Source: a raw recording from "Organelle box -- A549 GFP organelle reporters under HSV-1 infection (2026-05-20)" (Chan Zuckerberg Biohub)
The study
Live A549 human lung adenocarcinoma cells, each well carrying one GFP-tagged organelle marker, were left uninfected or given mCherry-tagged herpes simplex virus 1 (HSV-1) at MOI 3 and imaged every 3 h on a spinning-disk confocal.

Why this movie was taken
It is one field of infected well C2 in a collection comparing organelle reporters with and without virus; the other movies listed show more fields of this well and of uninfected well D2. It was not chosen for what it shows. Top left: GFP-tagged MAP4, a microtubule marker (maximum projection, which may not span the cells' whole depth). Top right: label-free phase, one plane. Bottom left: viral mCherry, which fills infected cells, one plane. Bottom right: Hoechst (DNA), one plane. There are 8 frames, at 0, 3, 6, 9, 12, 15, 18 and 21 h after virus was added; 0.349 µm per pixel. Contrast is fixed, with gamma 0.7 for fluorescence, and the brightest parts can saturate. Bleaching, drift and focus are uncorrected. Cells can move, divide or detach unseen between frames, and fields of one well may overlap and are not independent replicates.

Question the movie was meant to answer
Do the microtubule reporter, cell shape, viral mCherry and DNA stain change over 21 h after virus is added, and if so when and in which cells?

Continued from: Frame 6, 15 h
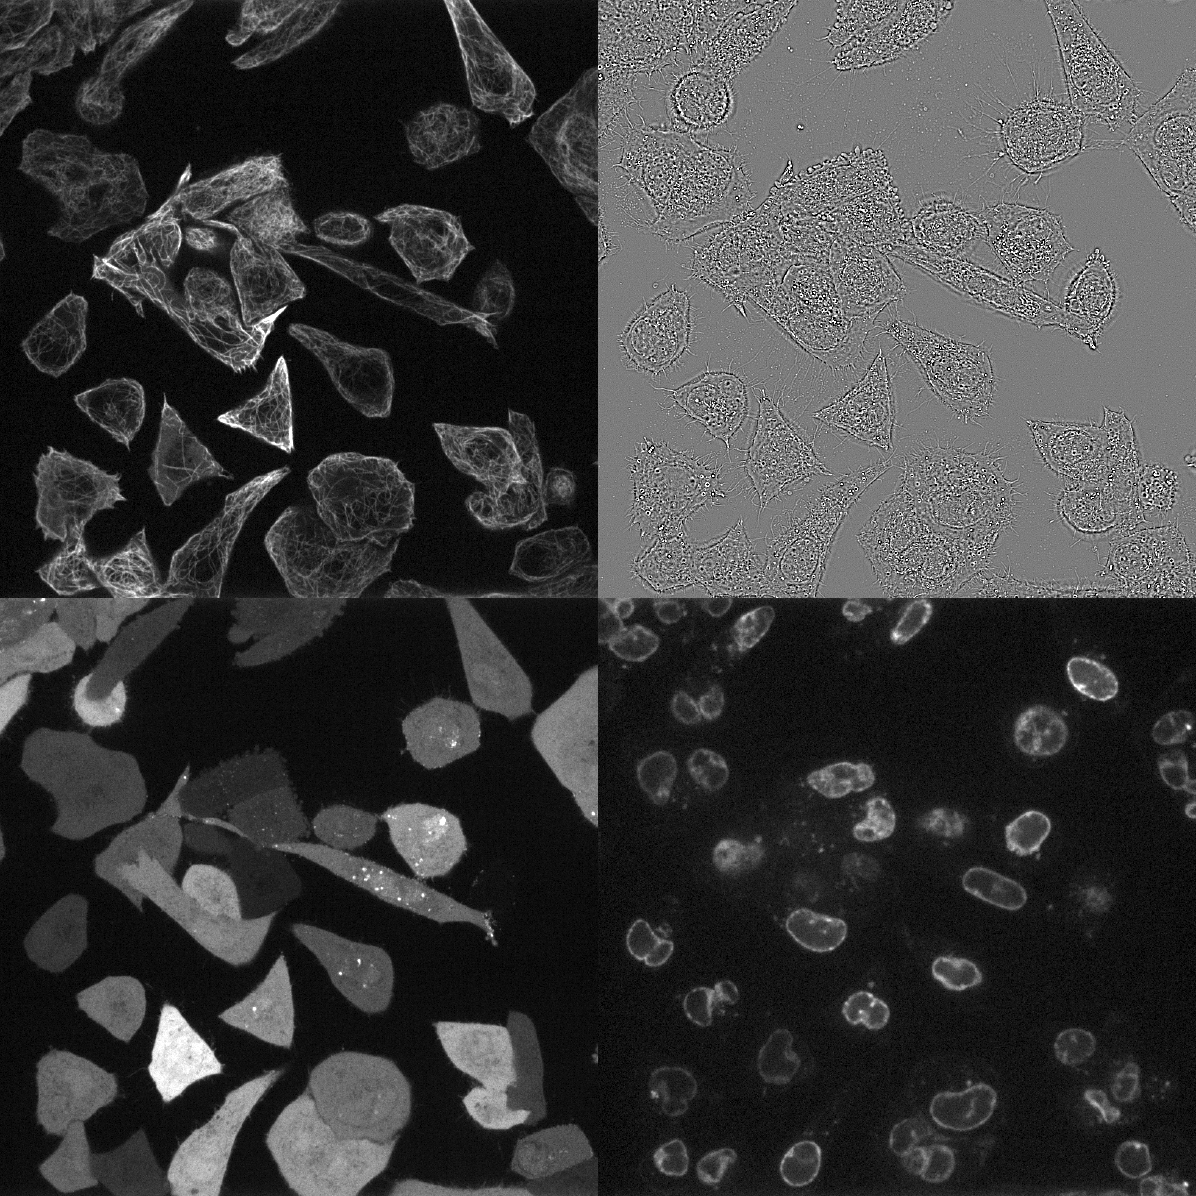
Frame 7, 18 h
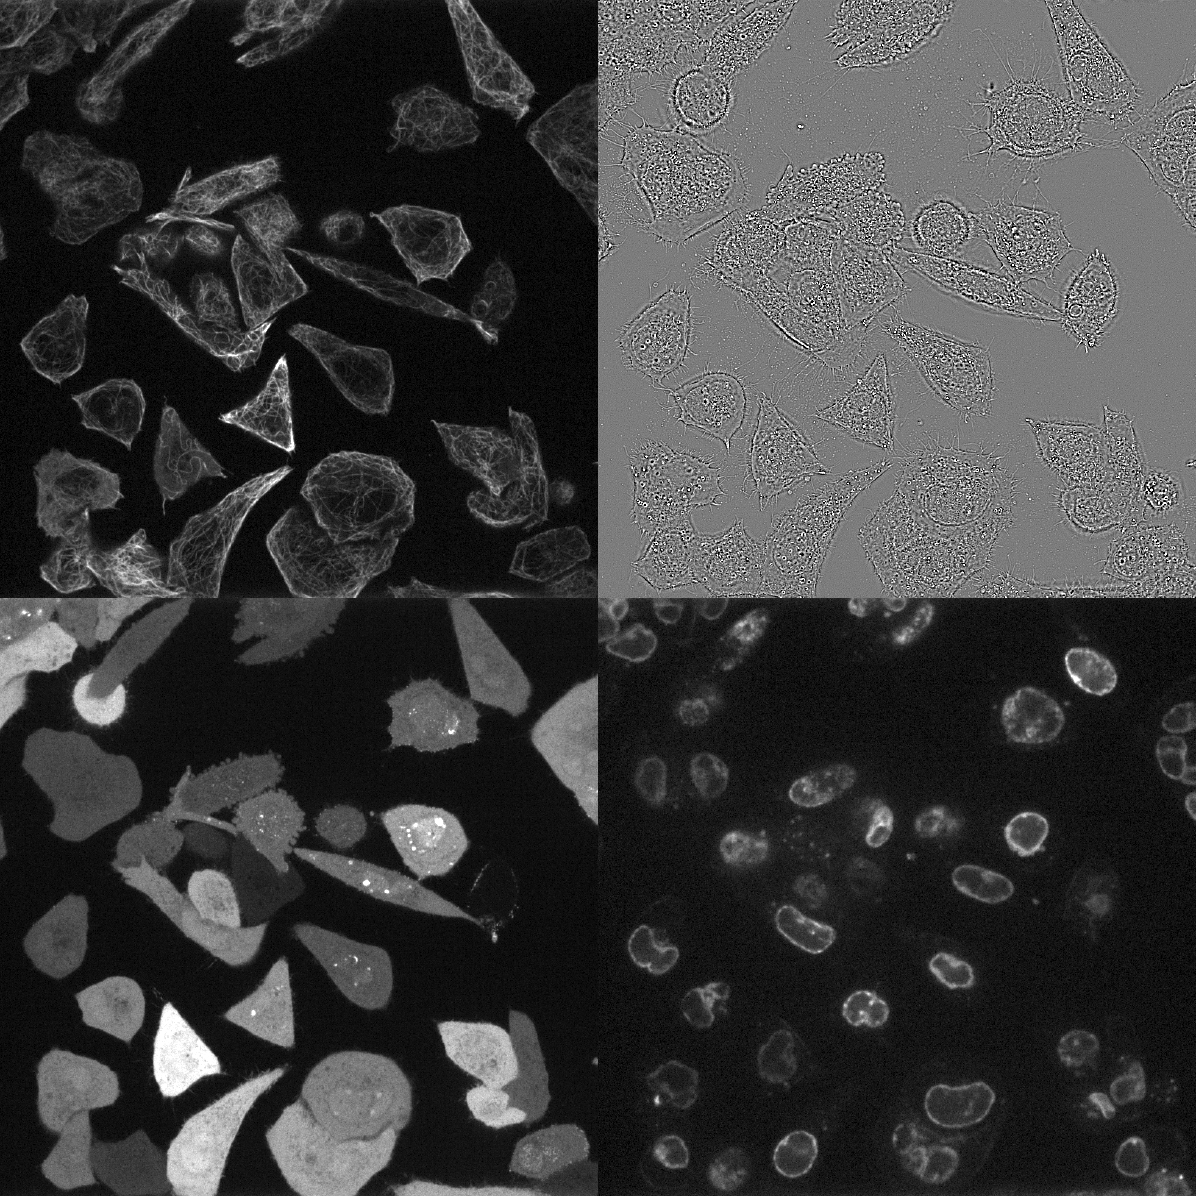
Contraction is now separating the late-expressing cells above the central cluster just as their viral expression climbs. The two that had flattened side by side at 15 h have pulled apart, with scalloped margins and stronger mCherry, and the right-hand one is compact and carries puncta. This supports the idea that infection contributed to their instability. The shorter spindle has gone from oval to round, whereas the upper-right cell has widened again with a ragged edge, so adhesion remains dynamic.

In the original leader the perinuclear mCherry puncta have grown, and the longer spindle now holds fewer, larger ones, suggesting coalescence of aggregates or vesicles.

The dim, previously round cell beside them still shows no rise in its faint internal signal, yet the mCherry particles have multiplied until they outline its surface. These are probably virions or membrane debris shed by neighbours, perhaps from the spindle's fragmenting tip.

Microtubule order is now failing in a second cell: the broad neighbour of the brightest one holds mostly smooth GFP-MAP4 haze with few distinct filaments, from polymer loss or MAP4 release. The brightest cell keeps its haze but now has a few looping microtubules around its centre, so its surviving polymer is being rearranged. A tapered cell at the lower edge with comparably strong mCherry keeps a crisp network, which argues against bleed-through. Many nuclei retain Hoechst rims.

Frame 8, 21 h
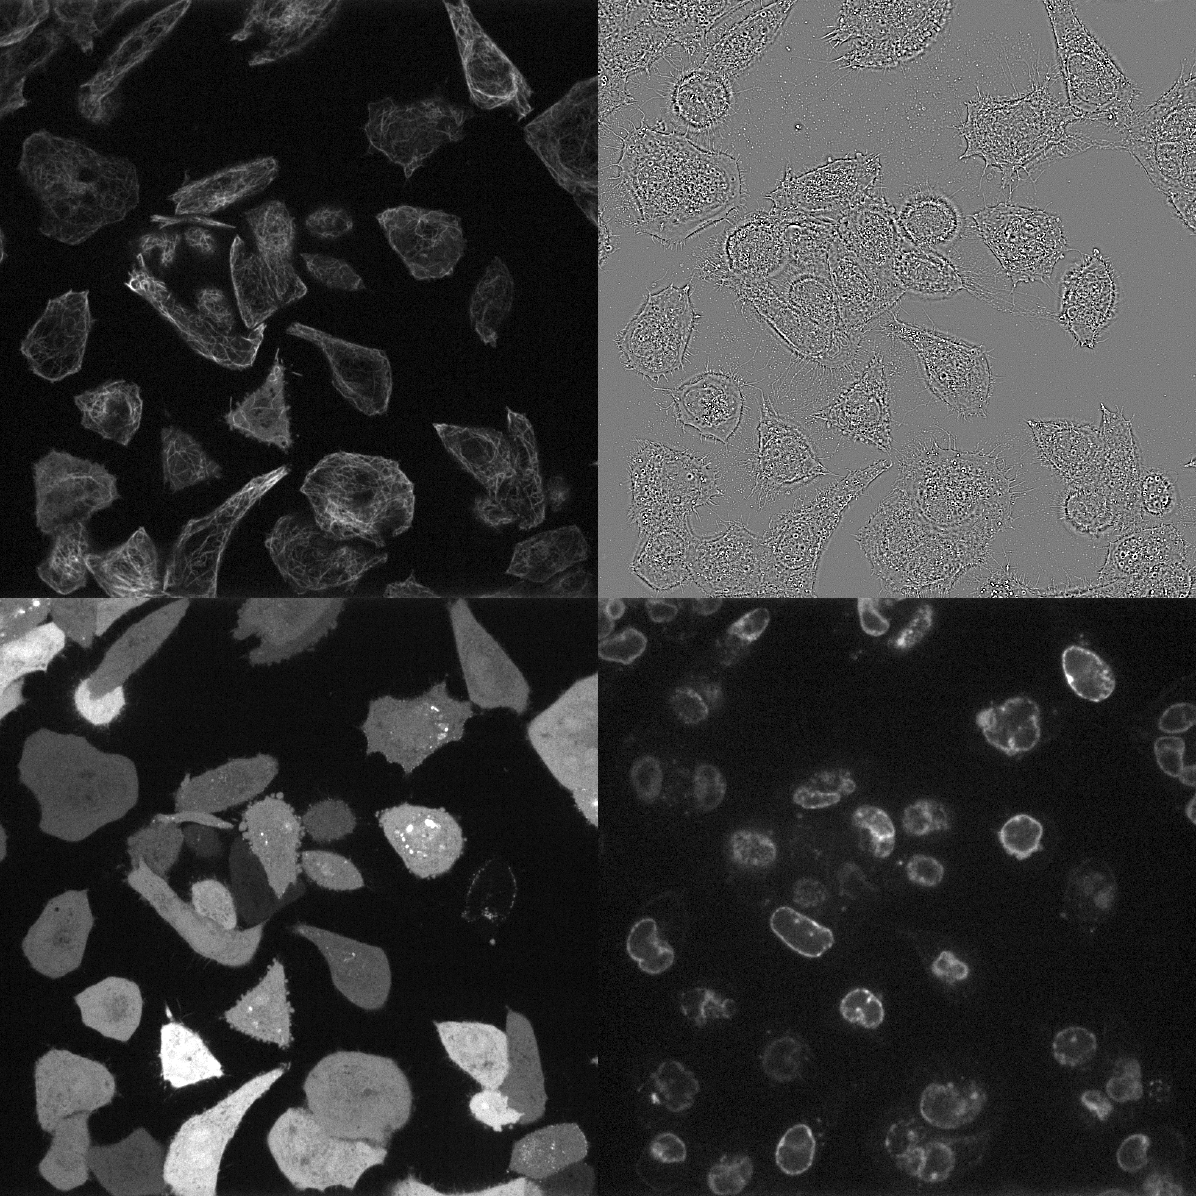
Contraction and surface blebbing now reach more infected cells, and some are losing prominent microtubule bundles. The longer spindle has collapsed into a short lens at its cluster end, leaving thin strands toward its old tip, so adhesion there has probably failed. The brightest cell has withdrawn its apex, losing about a fifth of its outline area and leaving an mCherry-positive remnant. The triangular cell below the cluster and the original leader have grown small blebs, which suggests weakened membrane-cortex attachment. All still retain mCherry, arguing against lysis.

In the triangular cell, GFP-MAP4 bundles give way to haze with fewer filaments, much as the brightest cell did at 12 h, while the original leader loses its strong edge bundles. The brightest cell's broad neighbour remains hazy. Local depolymerisation or MAP4 release could explain this. The large round cell keeps a bright network, so bleaching alone cannot. Some late-stage cells may therefore lose polymer, each at its own time, although in the brightest cell curled filaments still stand out from the haze.

The teardrop cell's nucleus has shrunk by more than a quarter into a compact, irregular shape, possibly early death, while many others keep Hoechst rims. More mCherry particles decorate the dim cell at the spindle's old tip, without clear expression inside it.

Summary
HSV-1 needs dynein to carry its capsids along microtubules to the nucleus, where its genome is expressed and replicated; these steps are known from other work and too small to see here. The cells began as flat islands with filamentous GFP-MAP4 and textured chromatin. By 3 h the central island had broken up while the upper sheet held, and by 6 h that had split too: cell cover fell from about 73% to 64% and then 47% of the field. mCherry was just detectable in three or four cells at 3 h, clear in a subset at 6 h, in most cells by 9 h and nearly field-wide by 12 h, so infection progressed unevenly.

From 6 h, the most advanced nuclei showed Hoechst rims around dark interiors, common by 12-15 h, probably as replication compartments displaced chromatin. Microtubules mostly stayed polymerised but changed layout, with peripheral bands at 6 h and curved, less radial filaments from 9 h. A few cells then lost filamentous order one by one: the brightest at 12 h, its broad neighbour by 18 h and the triangular cell at 21 h. Cells kept retracting and re-spreading. By 21 h some were blebbing, yet they retained mCherry, so widespread lysis was not evident.

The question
Yes for mCherry, DNA and shape; partly for microtubules. mCherry rises from background at 0 h to a subset at 6 h and nearly all cells by 12 h. Chromatin changes first in the leaders at 3-6 h and widely by 12-15 h. Cell shape changes at 3-6 h, often before mCherry is detectable. Uninfected fields, by contrast, fill in their gaps, keep textured nuclei and still divide, and other infected fields retract similarly. Handling alone is therefore unlikely; infection below detection and an inoculum effect are not separated.

Microtubules rearrange from 6 h, and three cells turn hazy between 12 and 21 h. This does not follow mCherry simply: the broad neighbour turned hazy at about a third of the brightest cell's mCherry, while a tapered cell with strong mCherry kept its network. GFP-MAP4 is dimmer overall by 21 h, but it also varies with focus and falls from its peak in uninfected wells, so the dimming cannot be assigned to virus.

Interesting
The dim cell held a faint diffuse signal just above background from 6 h without a clear rise, although mCherry particles reached its edge by 15 h and outlined it at 18-21 h. It kept filaments and became more angular, arguing that it remained alive. A small round cell at lower right also stayed mCherry-negative from 12 to 21 h, though it may lie partly out of plane. Either could have escaped entry, silenced the genome or been abortively infected, an outcome seen in single-cell studies of HSV-1 [PMC6570482]. I am confident of the pattern but not the cause; viral-genome FISH with ICP4 and envelope glycoprotein staining would separate these options.

mCherry puncta appeared in the original leader by 6 h, then grew and gathered near nuclei in several cells. They could be protein aggregates, lysosomes or virus-containing vesicles. Coalescence is only inferred at 3 h intervals; faster imaging with LAMP1 and capsid labels, plus dynein inhibition, would test it.

The haze appeared within one 3 h interval in the triangular cell and persisted in the brightest one, where a few filaments straightened, looped and curled within it. I am confident of the haze, less so of its cause: ICP0 can dismantle microtubules in other infected cells [PMC2882321], but MAP4 release would look alike. Imaging labelled tubulin alongside MAP4 and EB1 every few minutes would distinguish polymer loss from reporter release.

